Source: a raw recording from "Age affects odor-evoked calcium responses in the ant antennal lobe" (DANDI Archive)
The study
The authors image odour-evoked calcium signals in the antennal lobe of living clonal raider ants (Ooceraea biroi) and ask whether odour coding differs between young, nurse-like workers (about two weeks old) and older, forager-like workers (about two months old).

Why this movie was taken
It is one of many recordings with five general odorants, two alarm pheromones or paraffin oil solvent, odours at 3% or 48%; it was not chosen for what it shows. This 61-day-old worker received 3% 4-methyl-3-heptanol, an alarm pheromone, triggered from 2.4 to 7.4 s. GCaMP6s in Orco-positive olfactory sensory neurons reports calcium in their axons in the glomeruli. Two-photon imaging of the right lobe; up is lateral, right anterior, though the picture may be rotated or mirrored. Top row: mean of 4 planes 25-70 µm deep; bottom: mean of 4 planes 85-130 µm deep. Left: fluorescence, contrast set per row. Right: dF/F against the first 3 volumes (dark grey none, brighter a rise, black a fall). 40 volumes, 1.21 s apart, 0-47.18 s; 0.385 µm per pixel. Only 8 of 33 planes are used, so some glomeruli are missed. Planes are aligned in x and y only: depth shifts can cause flicker or mottling, and bleaching slow dimming.

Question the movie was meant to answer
Does calcium in the sensory axons change around the odour period, and if so where, when and in which direction?

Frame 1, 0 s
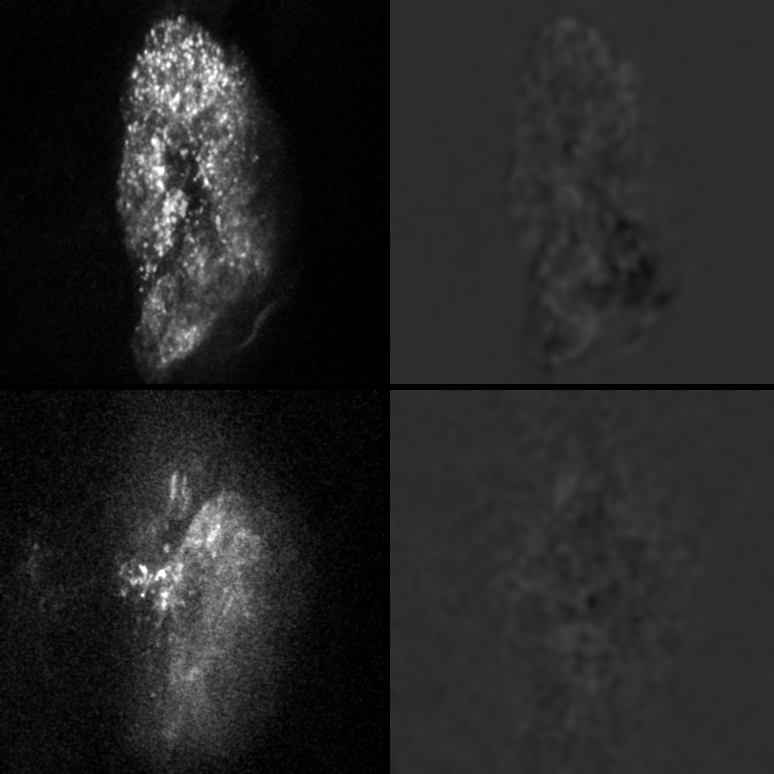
The sensory axons of the ant's right antennal lobe are at rest, about 2.4 s before the odour trigger. Olfactory sensory neurons in the antenna use odorant receptors with the co-receptor Orco; in insects generally, axons carrying the same receptor converge on one glomerulus, where they synapse onto projection neurons and local interneurons. Odour binding depolarises these neurons, and spikes reaching their terminals open calcium channels, driving transmitter release. GCaMP6s reports that presynaptic calcium, not the output of the lobe, and its slow decay will outlast the spiking.

Resting GCaMP6s fluorescence marks the axons: the shallow planes show densely packed, speckled terminals around a darker core, probably with few labelled axons, while the deeper planes show dimmer, streaked neuropil and a few bright clusters beside it, probably axon bundles and deep glomeruli. The dF/F maps are nearly flat. A faint deficit toward the anterior-medial side of the shallow lobe is not an odour response; it precedes the stimulus and compares one volume with a three-volume mean that includes it, so a small depth shift or a spontaneous fluctuation could explain it.

The test is whether 3% 4-methyl-3-heptanol, an alarm pheromone, recruits a few specific glomeruli, many, or none of those sampled in this forager-aged worker.

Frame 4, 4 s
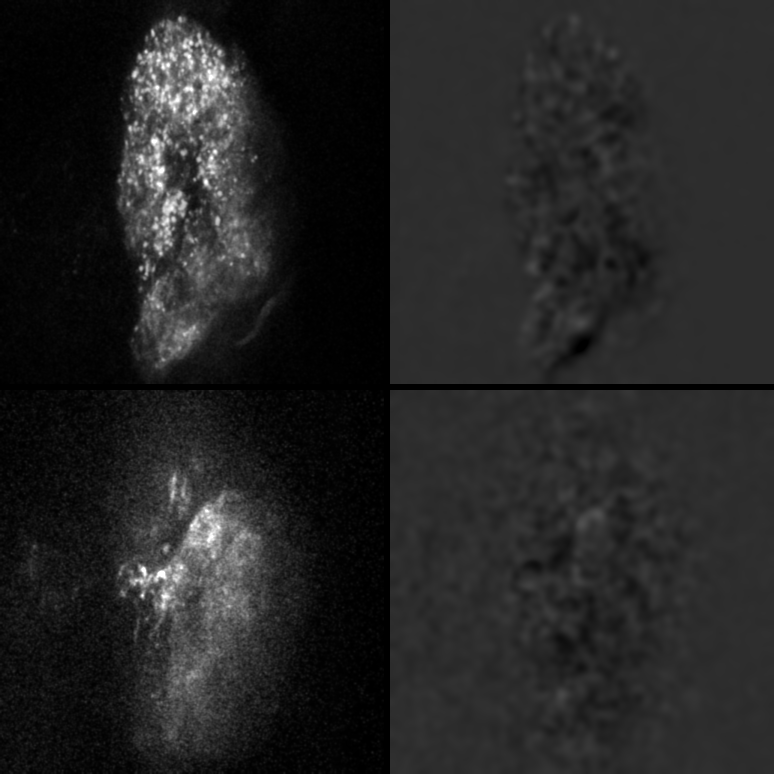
The sampled sensory axons show no clear calcium rise about 1.2 s after the odour trigger. Receptor neurons usually respond within a few hundred milliseconds of contact, but odour may still be travelling to the antenna, and one volume takes 1.21 s. A response confined to unsampled glomeruli is also possible.

The strongest change is a fall along the medial margin of the shallow lobe. It was already faintly present in the volume at about 2.4 s, around the trigger, so odour-driven inhibition is a poor explanation. The tissue has probably shifted slightly in depth: both depths have become mottled, and fine processes beside the deep bright cluster have come into view. The earlier anterior-medial deficit disappeared by the next volume, which also fits fluctuation or movement.

A faint, rounded rise near the lateral end of the deep neuropil resembles a glomerulus in size and shape. It could be the beginning of a local response, but it barely exceeds the surrounding mottling and needs to persist or grow.

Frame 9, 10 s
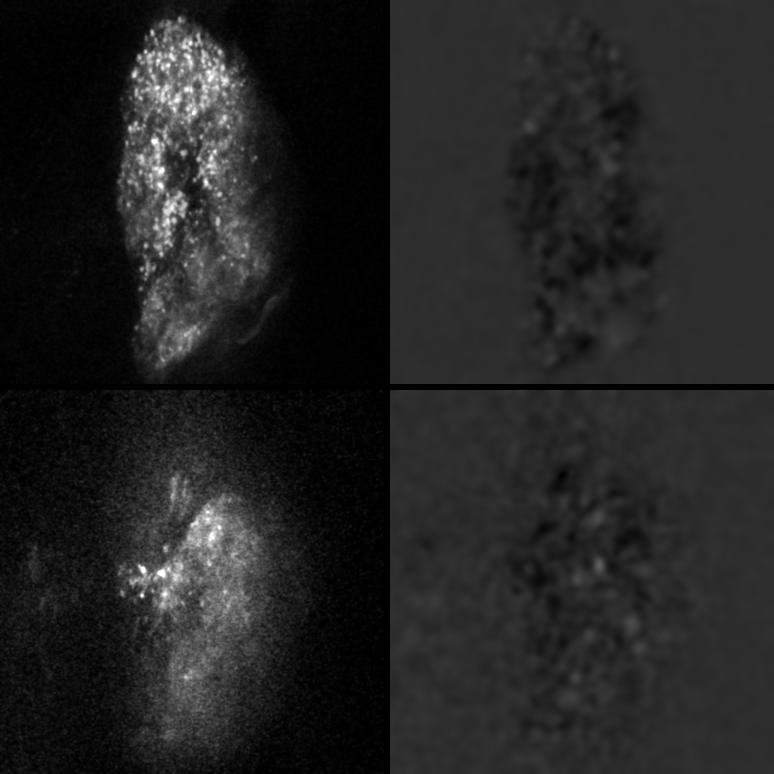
The deep lateral axons produced a weak, brief candidate response, but the sampled lobe showed no strong or sustained one. The rounded rise seen at 4 s strengthened to about 13% over a patch some 11 µm wide at about 4.8 s, roughly 2.4 s after the trigger, then largely faded by 6-7 s, while odour was still scheduled. Receptor-neuron adaptation or presynaptic inhibition by local interneurons could shorten a real calcium transient in one glomerulus.

Movement remains a strong alternative. In the same volume, a comparable patch rose in the anterior-medial shallow lobe and turned into a fall of about 10% one volume later, too abrupt a reversal for GCaMP6s decay alone, as the shallow terminals rearranged widely. About 2.3 s after odour end, the deep neuropil keeps only a few small bright spots among mixed rises and falls, which look more like shifted terminals than a whole active glomerulus.

Both depths also dim by about 6% overall between 1 and 8.5 s, starting in the volume around the trigger. So broad a loss is probably bleaching or settling tissue rather than odour-driven inhibition, although its timing alone cannot exclude that. The medial-margin fall has weakened unevenly.

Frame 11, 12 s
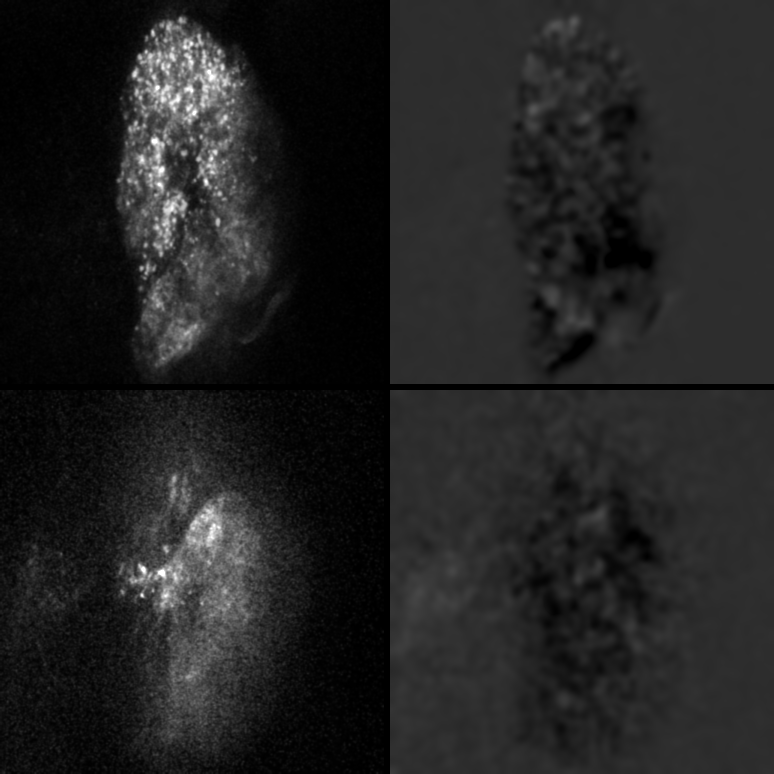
The lobe probably moved abruptly in depth between about 11 and 12 s, because the sensory axons change at many unrelated sites within one volume, more than 4 s after the odour was due to end. In the shallow lobe, deep falls appear at the anterior-medial margin and the medial tip, beside patchy rises, while terminals at the lateral tip brighten. The thin process outside the anterior-medial border also changes, leaving a paired rise and fall as expected from displacement. The deep neuropil, already below baseline at 11 s, falls only slightly further. Delayed inhibition or the end of tonic firing could lower presynaptic calcium, but would not readily explain the altered process or the mixed signs in the shallow lobe.

A small rounded rise in the anterior-medial shallow lobe at 11 s is gone one volume later, so it is not a reliable late response. At the bright terminals near the lateral end of the deep neuropil, the candidate site is back at baseline at 11 s and rises again by about 5% at 12 s. Residual calcium from an odour response should only decay, so this return points to terminals re-entering the sampled planes or to new spontaneous activity.

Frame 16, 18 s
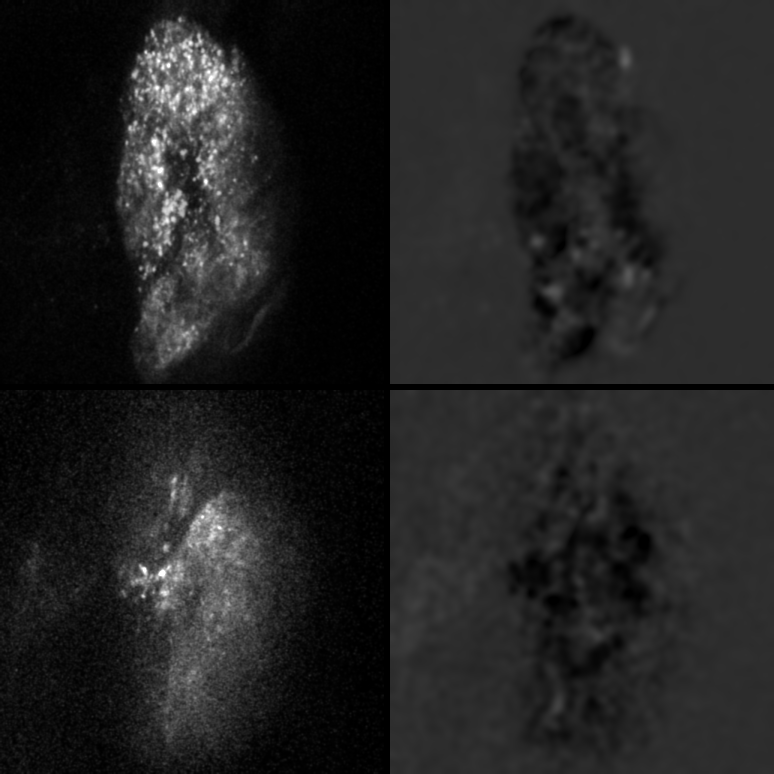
The lobe's sensory axons show no change 5-11 s after the scheduled odour end that can be tied to the odour; most of what changes looks like continuing tissue movement. The anterior-medial fall in the shallow lobe shrinks by 13 s, deepens again at 17 s, then breaks into mixed rises and falls by 18 s. Sustained inhibition of one set of axons should not jump back and forth like this, whereas terminals moving in and out of the sampled planes would. The brightening at the lateral tip has also gone.

In the deep neuropil, the lateral candidate site climbs to about 11-13% at 13-15 s, nearly its height during the odour, then sinks to baseline by 17-18 s. A site that repeats its rise 6-7 s after the odour should have ended is weak evidence for an odour response; spontaneous activity or the same terminals returning to plane would both do this. A second patch in the central deep neuropil rises by about 16% at 14.5 s and is gone one volume later. The surrounding neuropil and the posterior part of the bright cluster fall by 16-18 s, so depth drift, perhaps with bleaching, is likely.

One narrow spot on the anterolateral shallow border emerges at 15-16 s and stays. It is probably a terminal entering the planes; spontaneous activity is possible, but its late onset argues against a direct odour response.

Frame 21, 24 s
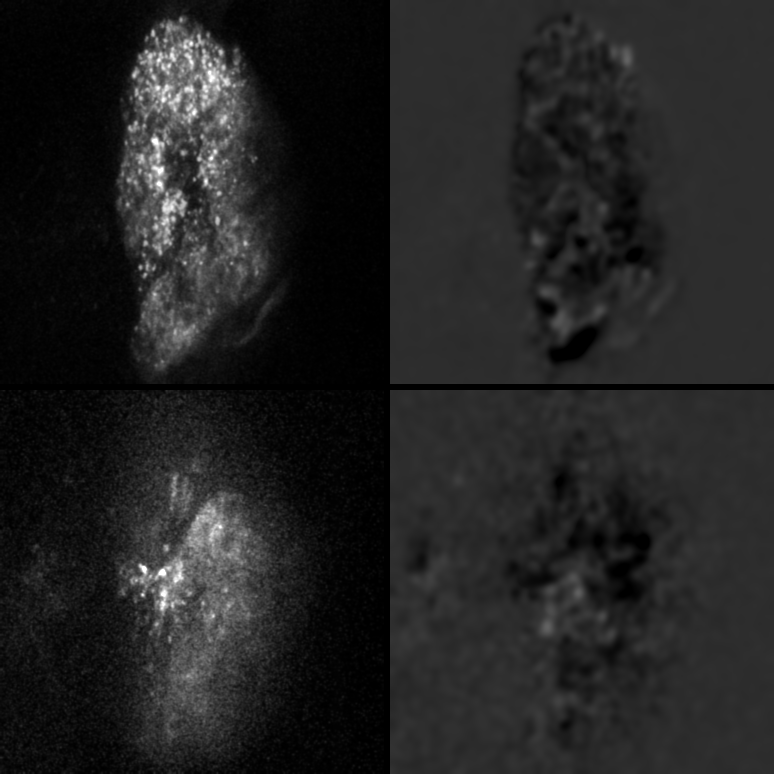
The deep part of the lobe has probably shifted again, bringing a different set of sensory terminals into the sampled planes; a late odour response is less likely. From about 21 s, more than 13 s after the scheduled odour end, a rise appears beside the deep bright cluster, forms an arc by 22 s and persists in altered shape to 24 s. Speckled terminals spread medially from the cluster in the same place, partly hiding the neuropil's straight posterior border. Terminals around the rim of one glomerulus could give such an arc, so spontaneous calcium entry there cannot be excluded.

Movement explains more of the scene. The anterolateral deep neuropil stays low, and faint tissue posterior to the lobe dims by 24 s. In the medial end of the shallow lobe, a crescent-shaped rise grows from about 22 s to nearly 20% along the edge of a compact fall, the pairing expected when bright terminals are displaced. The medial-tip fall deepens and sharpens, while the thin process outside the border dims at 23 s and brightens at 24 s. Inhibition of sensory axons would not change that process too. The narrow anterolateral spot still persists, consistent with a terminal that entered the planes earlier.

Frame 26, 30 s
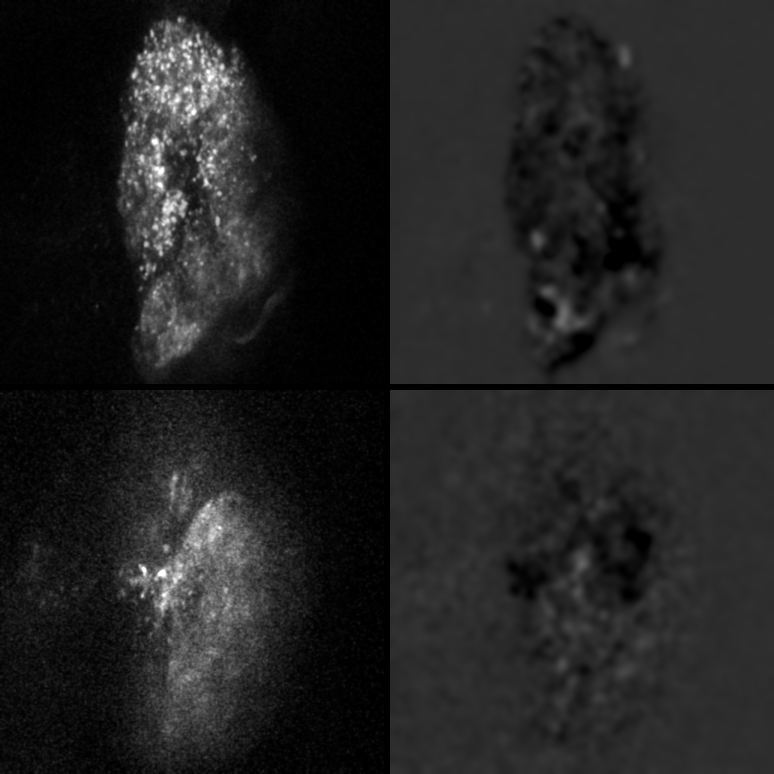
The deep sensory terminals that came into view earlier appear to be leaving the sampled planes again, 17-23 s after the scheduled odour end. The arc beside the bright cluster is still distinct at 25-27 s, weakens at 28 s, and is replaced by diffuse speckles at 29-30 s. Meanwhile the terminals medial to the cluster dim, and the straight posterior border of the neuropil becomes clear again. Decaying calcium could dim the arc but would not restore that border, so this favours a depth shift over late activity in one glomerulus. The posterior part of the cluster falls again from 27 s, probably as its terminals go out of plane.

In the medial end of the shallow lobe, the crescent-shaped rise reaches about 30% at 27-30 s, still fitted against its compact fall. Calcium entry into the terminals along that rim is possible, but displacement explains both halves. The fall along the anterior-medial margin, already broad at 23 s, becomes more continuous by 30 s. Drift plus some bleaching is likely; slow loss of resting calcium cannot be excluded. The medial-tip fall, however, weakens at 28-29 s and returns at 30 s, too reversible for bleaching. The narrow anterolateral spot stays, as a displaced terminal would.

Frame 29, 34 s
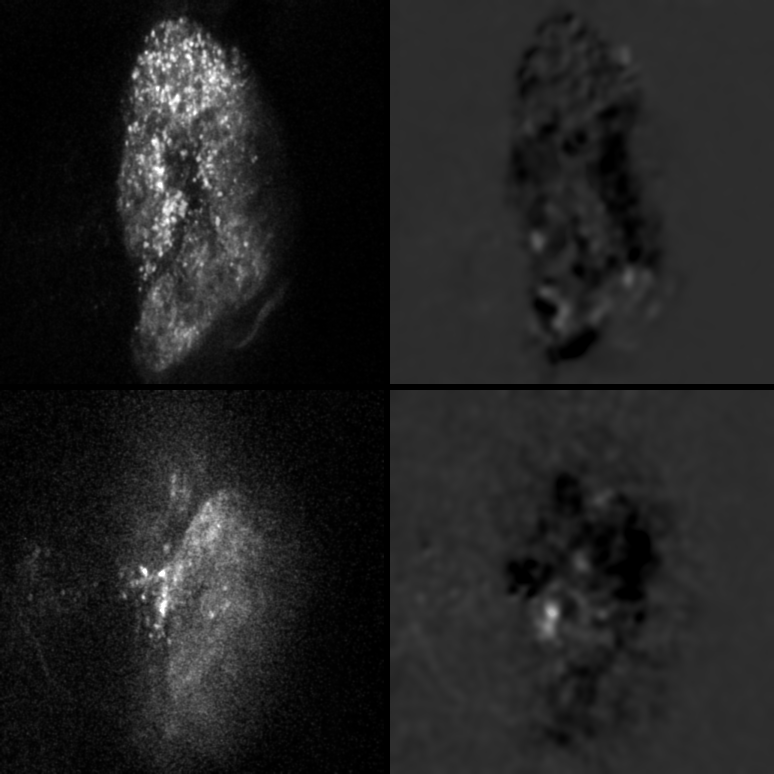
The lobe has probably shifted again, returning sensory terminals to the deep planes about 26 s after the scheduled odour end. A compact rise flanks the medial side of the deep bright cluster, faint at 31-33 s and about 55% at 34 s, the largest rise so far. Several bright terminals appear there within one volume and along the neuropil's posterior border, near where the earlier arc came and went. A spontaneous calcium transient in those axons is possible, but separate speckles appear inside the neuropil, a faint thin process shows posterior to the lobe from 33 s, and falls spread through the anterolateral neuropil and the processes lateral to the cluster. One active glomerulus would not alter all of these.

The shallow lobe agrees. Its lateral tip brightens only at 33 s, the medial-tip fall weakens then and returns at 34 s, and the anterior-medial corner turns from fall to mixed rise as the outlying process changes. The anterior fall now forms a longer band, probably drift with some bleaching, though reduced resting calcium is not excluded.

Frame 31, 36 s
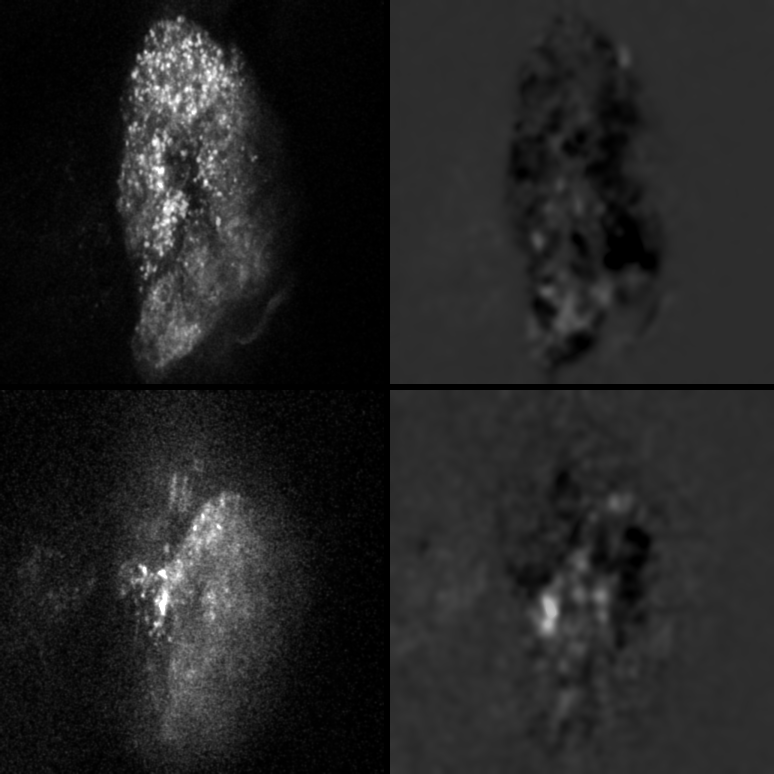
The deep part of the lobe probably makes its largest shift of the recording, exchanging sensory terminals within the sampled planes about 28-29 s after the scheduled odour end. Between 35 and 36 s, the deep neuropil outside the cluster brightens by about 10% in one volume, from well below baseline almost back to it, while the shallow lobe stays dim. Calcium entry into many deep axons could do this, but the neuropil's pattern is rearranged at the same time: the anterolateral fall expands into one block at 35 s, then shrinks to an anterior strip by 36 s, as rises appear centrally and bright terminals emerge at the lateral end. The fall over the posterior part of the cluster also weakens, and the thin process posterior to the lobe fades. Such recovery argues against bleaching as the main cause of the earlier deep dimming.

The compact rise beside the cluster strengthens to about 80% at 35 s and holds at 36 s, so sustained calcium entry into those axons remains possible. In the shallow lobe, terminals near the anterior-medial corner dim abruptly at 35 s and stay low, while the outlying process changes and the lateral tip brightens for only one volume. Inhibition could lower calcium at that corner, but would not explain these coincident changes at both depths.

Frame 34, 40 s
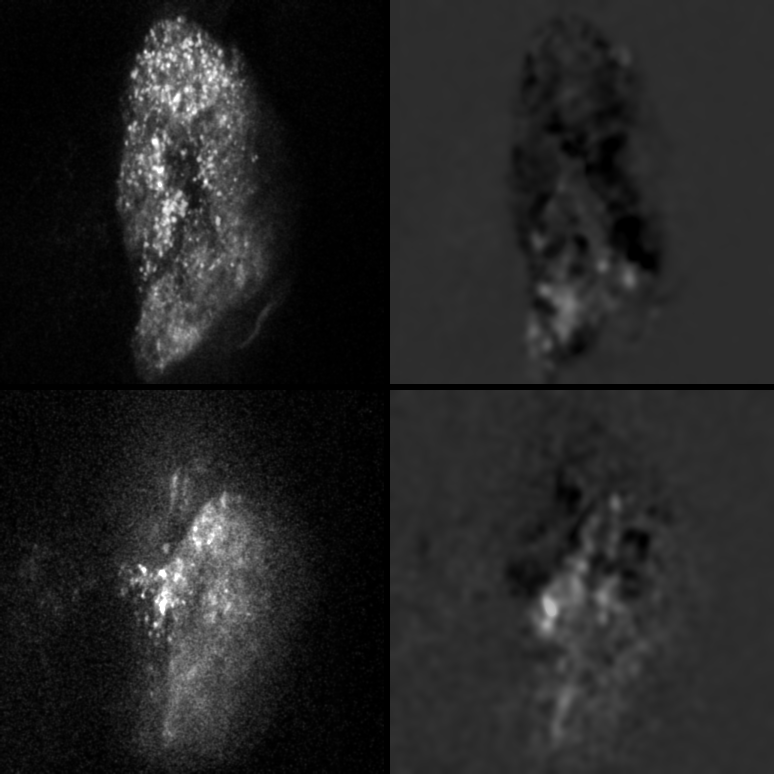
The lobe is probably continuing to drift in depth, so its sensory terminals are being resampled rather than responding to the alarm pheromone, which was due to end about 30-32 s earlier. The deep neuropil as a whole rises above its baseline, to about 5% at 40 s. In it, rises follow the straight posterior border: a streak along its medial part is clear from 38 s, and thin lines extend laterally by 39-40 s. The compact rise beside the cluster remains near 80% but gains a broader, weaker patch. A line tracing an anatomical edge is expected when that edge moves; calcium entry into one glomerulus should instead fill a rounded patch, although activity in the compact spot cannot be excluded.

The medial end of the shallow lobe brightens abruptly at 38 s, by about 10% overall and over 30% in places, and holds, while the rest of the shallow lobe stays below baseline. A late calcium rise in those axons is possible, but the medial-tip fall contracts and the anterior fall becomes a diagonal band in the same volumes, which favours displacement. The narrow anterolateral spot has faded gradually since about 27 s and is weak by 40 s, as if its terminal were drifting slowly out of plane.

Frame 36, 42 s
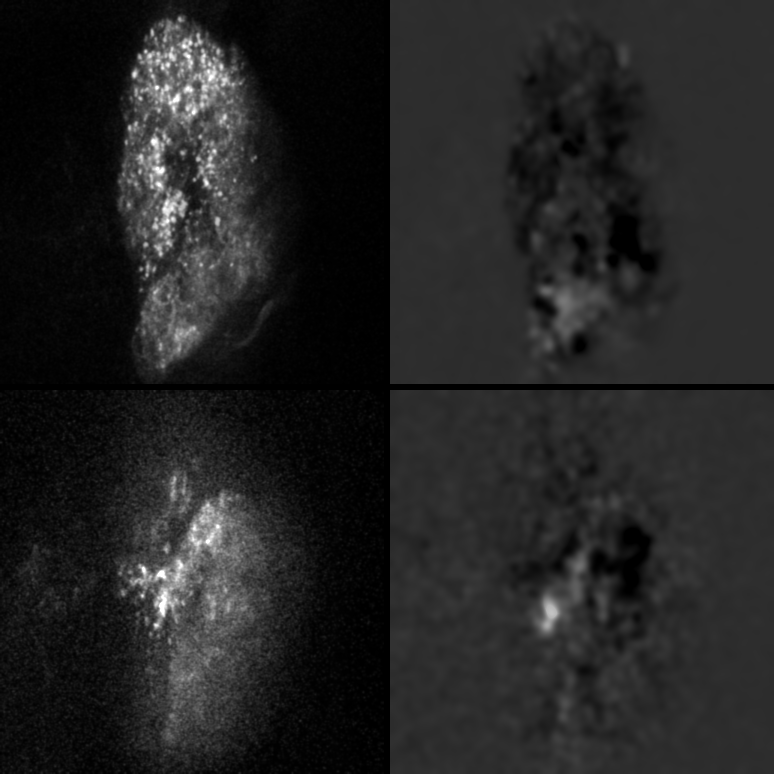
The lobe is probably shifting in depth again, about 34 s after the scheduled odour end, so these changes still say little about how the sensory axons encode the alarm pheromone. In the deep neuropil, a thin rise outlines the curved lateral margin at 41 s and mostly fades by 42 s, along with the rises on the straight posterior border. The whole deep neuropil drops by about 8% in that one volume, back below baseline, and the anterolateral fall grows into one block, while falls over the posterior cluster and its lateral processes weaken. Such opposite changes fit terminals being exchanged between planes better than bleaching or shared inhibition.

The compact rise beside the cluster barely changes while its surroundings dim, so it narrows to its bright core. Spontaneous calcium entry into a few axons remains possible there, but so does a bright terminal staying in plane.

In the shallow lobe, the diagonal fall contracts into a block near the anterior-medial corner. The outlying process shows a paired rise and fall at 41 s that is not evident at 42 s, consistent with displacement. The narrow anterolateral spot stays faint.

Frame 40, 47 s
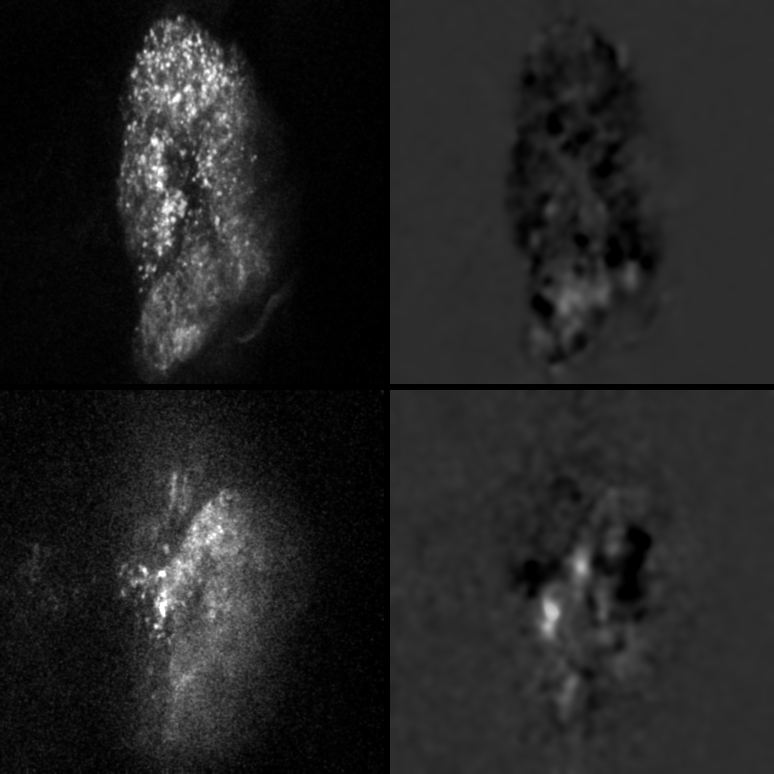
The recording ends with the lobe probably still shifting in depth, about 40 s after the scheduled odour end, and the sensory axons show no late response that can be separated from that motion. In the deep neuropil, the streak along the posterior border returns at 44 s and weakens by 47 s, while the posterior part of the cluster falls again. The compact rise beside the cluster holds near 75-80%. A second compact rise, where the cluster meets the lateral neuropil, sharpens from about 30% to 60-65% at 46-47 s, just as the lateral terminals blur into a continuous band. Spontaneous calcium entry could brighten either compact spot, but would not explain the other changes.

In the shallow lobe, the anterior-medial fall breaks up at 44 s, re-forms by 46 s and breaks up again at 47 s, too reversible for bleaching alone.

Overall, two weak rises fell within the odour period: the deep lateral patch at about 4-5 s, which rose about as high again at 13-15 s, and a shallow anterior-medial patch lasting one volume. Neither is tied to the odour by more than its timing, and movement could explain both. The sampled axons therefore give no convincing response to 3% 4-methyl-3-heptanol, although unsampled glomeruli may have responded.

